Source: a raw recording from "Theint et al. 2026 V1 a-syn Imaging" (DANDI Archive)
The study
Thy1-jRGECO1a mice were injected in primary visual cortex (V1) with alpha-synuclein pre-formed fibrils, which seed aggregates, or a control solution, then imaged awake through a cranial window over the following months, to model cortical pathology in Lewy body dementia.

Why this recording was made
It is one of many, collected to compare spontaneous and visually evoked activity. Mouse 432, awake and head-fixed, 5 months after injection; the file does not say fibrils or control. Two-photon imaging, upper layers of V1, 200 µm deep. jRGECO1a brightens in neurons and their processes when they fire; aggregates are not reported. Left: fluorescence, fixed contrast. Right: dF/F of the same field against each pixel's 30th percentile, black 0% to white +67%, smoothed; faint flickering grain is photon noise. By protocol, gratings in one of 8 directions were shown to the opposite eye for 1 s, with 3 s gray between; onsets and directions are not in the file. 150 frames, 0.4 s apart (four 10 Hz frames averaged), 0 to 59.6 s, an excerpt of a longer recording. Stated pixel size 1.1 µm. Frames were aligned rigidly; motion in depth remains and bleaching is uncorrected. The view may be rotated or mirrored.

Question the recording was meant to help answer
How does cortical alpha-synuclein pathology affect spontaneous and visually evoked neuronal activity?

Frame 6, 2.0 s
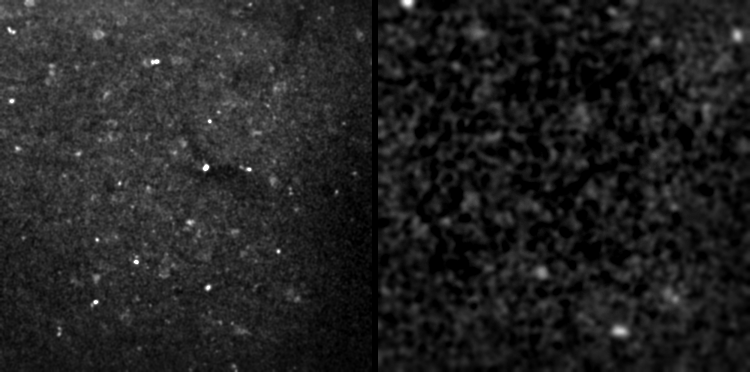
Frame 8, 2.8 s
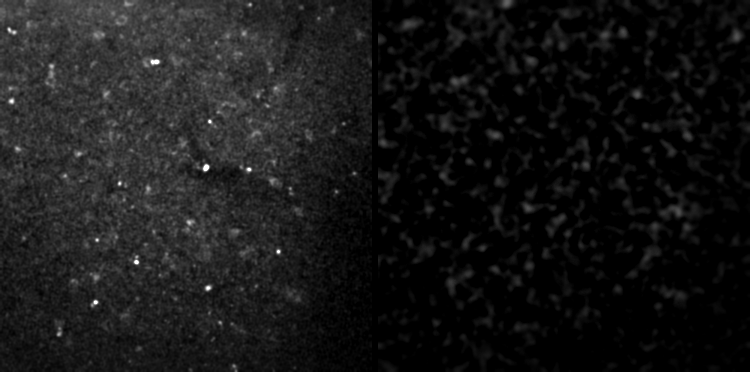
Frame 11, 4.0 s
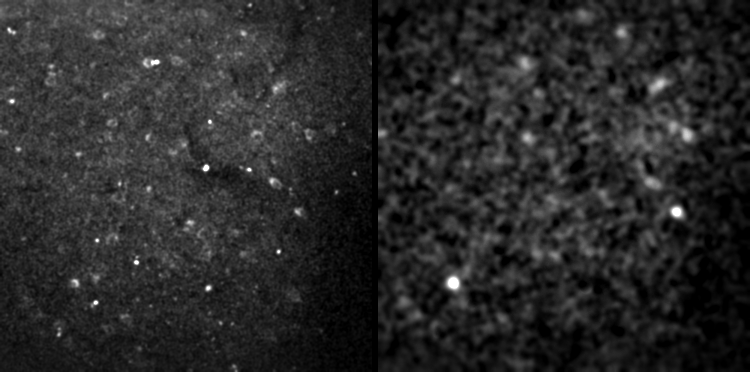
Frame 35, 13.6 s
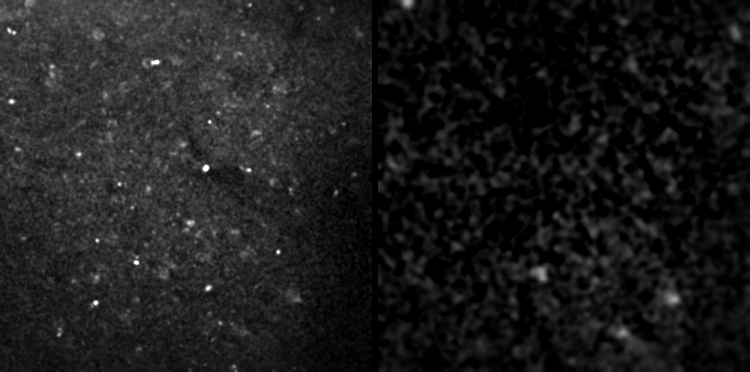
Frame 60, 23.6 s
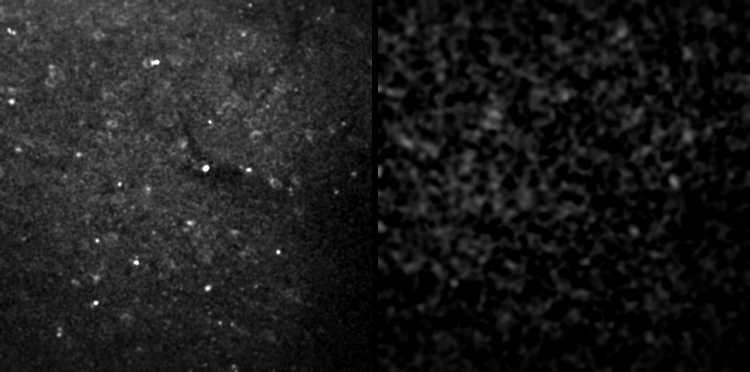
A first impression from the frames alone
The ring cell's response strengths nearly repeat after 32 s, suggesting a fixed order of 8 directions and reproducible tuning. Seen in the kymograph, which samples this cell in every frame: responses near 5.6 and 9.6 s are moderate, near 13.2 s weak, near 17.6 s very strong, near 21.6 and 25.6 s weak. Eight cycles later, near 37.6 and 41.6 s they are moderate, near 45 s weak, near 49.6 s very strong, and near 53.6 and 57.6 s weak. The first pair (1.6 against 33.6 s) matches poorly. The strong response near 29.6 s would recur at 61.6 s, after the excerpt. The lower-left soma also fires at both 3.2 and 35.2 s. Inference: 8 gratings at 4 s make a 32 s block, so a fixed order would give this match and allow tuning to be recovered without a log. Strong responses 3 cycles apart within a block could be two effective directions.

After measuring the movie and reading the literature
Visual responses repeat every eight stimuli, hinting fixed order
In an awake mouse watching moving stripes, the strengths of one neuron's responses, and more weakly the activity pattern across the imaged field, resemble themselves eight stimuli (32 s) later, probably because the eight stripe directions were shown in the same order each time.

A neuron in visual cortex that prefers one stripe direction should respond strongly whenever that direction returns. If eight directions are shown every 4 s in one fixed order, its series of strong and weak responses should repeat after 32 s. The first reader saw this in one ring-shaped cell. The tests that would decide, a stimulus log and the full 150 s recording, are not available here.

The cell is real and distinct from the soma just above it. The field follows a 4.0 s rhythm (62% of the variance of its mean signal), as the protocol says. The cell's fifteen responses repeat at lag 8 with r = 0.91 over 7 pairs, beyond all other lags (shuffle p 0.004; 0.006 after choosing among lags 1-8). The reader's description, including the poor first pair, is right. But the best of 80 regions would reach this by chance one time in five.

The field gives the stronger evidence. After removing the common response, the pattern over 80 active regions correlates 0.13 at lag 8 and hardly or negatively at lags 1-7. Lag 8 beats lags 7 and 9 in 6 of 6 analysis variants (p 0.006 or less) and without the ring cell. It is weaker on the right, absent in the bottom half, needs a stimulus-aligned window and does not appear in fine time courses.

Repetition elsewhere is mixed. Of 4 other grating movies, mouse 641 passes clearly by ROI (p<0.001) but not on a grid (p 0.09); mouse 969 passes only on a grid (p 0.02); mouse 308 and the same mouse at 73 µm do not pass. Pooled, the four do (p 0.0003 by ROI, 0.004 on a grid). The 1 black-screen movie does not. Lags 10-11 are also raised in the pooled grid test, so long lags carry some bias, but the contrast with neighbouring lags survives with no detrending.

The best explanation for this recording is a fixed order (about 80%). The main rival is a random order with a lucky match (15%); simulated block-random orders gave this much similarity in about 1% of runs or fewer. Averaging and alignment have no 32 s period; the short excerpt is the real limit. Two effective directions in the ring cell remain untested.

The source paper could not be opened and the record does not state the order. The nearest paper opened, PMC6181368, shows ordinary eight-direction tuning in this type of mouse; random blocks are used elsewhere. This is therefore probably a property of the stimulus program combined with ordinary tuning. It says nothing on alpha-synuclein, as the injection is unknown.

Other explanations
1. Random or block-random order with a lucky match, about 15%. It could give one cell's r=0.91 (p 0.20 over 80 ROIs) and fits the weak mouse 308 and 73 µm results, and raised lag 11. It fits poorly with the population lag-8 peak here and in mouse 641.
2. Slow drift, arousal, bleaching or the detrending step, about 4%. These may explain raised lags 10-11 in the pooled grid analysis. They should not raise lag 8 above 7 and 9; that contrast holds with no detrending (p 0.004 ROI, <0.001 grid).
3. Contamination from the neighbouring soma or neuropil. Unlikely: the two cells fire at different times, and r stays 0.91 without correction.
4. Processing. Saturation is 0.05% of pixels and no consecutive frames are identical. Four-frame averaging gives exactly 10 samples per cycle, so it does not alias; a per-pixel baseline and rigid alignment have no 32 s period (inference). The spontaneous movie, processed alike, shows no peak, though it is an imperfect control (2 months, larger motion). The excerpt cannot create the repeat but leaves only 7 pairs, so chance is the real risk.

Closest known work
Nearest: PMC6181368 (opened, passages): Thy1-jRGECO1a mice, V1, eight grating directions, tuned responses over 5 trials. Same indicator and class of stimulus; anesthetized, directions known. Left as new: only that a fixed order is suggested by the unlabelled movie itself.
PMC6448874 (opened, passages): eight directions in mouse V1, random order in each repetition. Shows that random blocks are a common alternative.
PMC9981605 (opened, passages): predictable rotating against random grating sequences in V1; predictability changes response gain. Differs in 4 Hz stimuli and known order.
PMC8643497 (opened, passages): cortical activity in alpha-synuclein mice, scored by whisking and stationary epochs in the passages seen; no grating sequence found.
PMC10849505 (abstract opening only, not opened): sequence learning in V1; not tested here.

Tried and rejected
A lag-8 test with the window set by the field's trough cut out the first cycle and mixed two responses (p 0.043); replaced by a window scan and a rule based on the field's peak. Choosing that rule after the first test is a freedom that the p values do not count. Full time-course vectors did not show it. Splitting cells by early or late peak: both groups show lag 8 (p 0.014 and 0.006). Grouping lags modulo 8 to name the order: too weak. Matching direction similarity across movies: mixed; mouse 641 fits both mouse 432 movies best at a shift of one stimulus (r 0.47 and 0.74), but pairs with the spontaneous movie reach 0.43 and other pairs disagree, so it is not used. The lower-left soma as support: rejected.

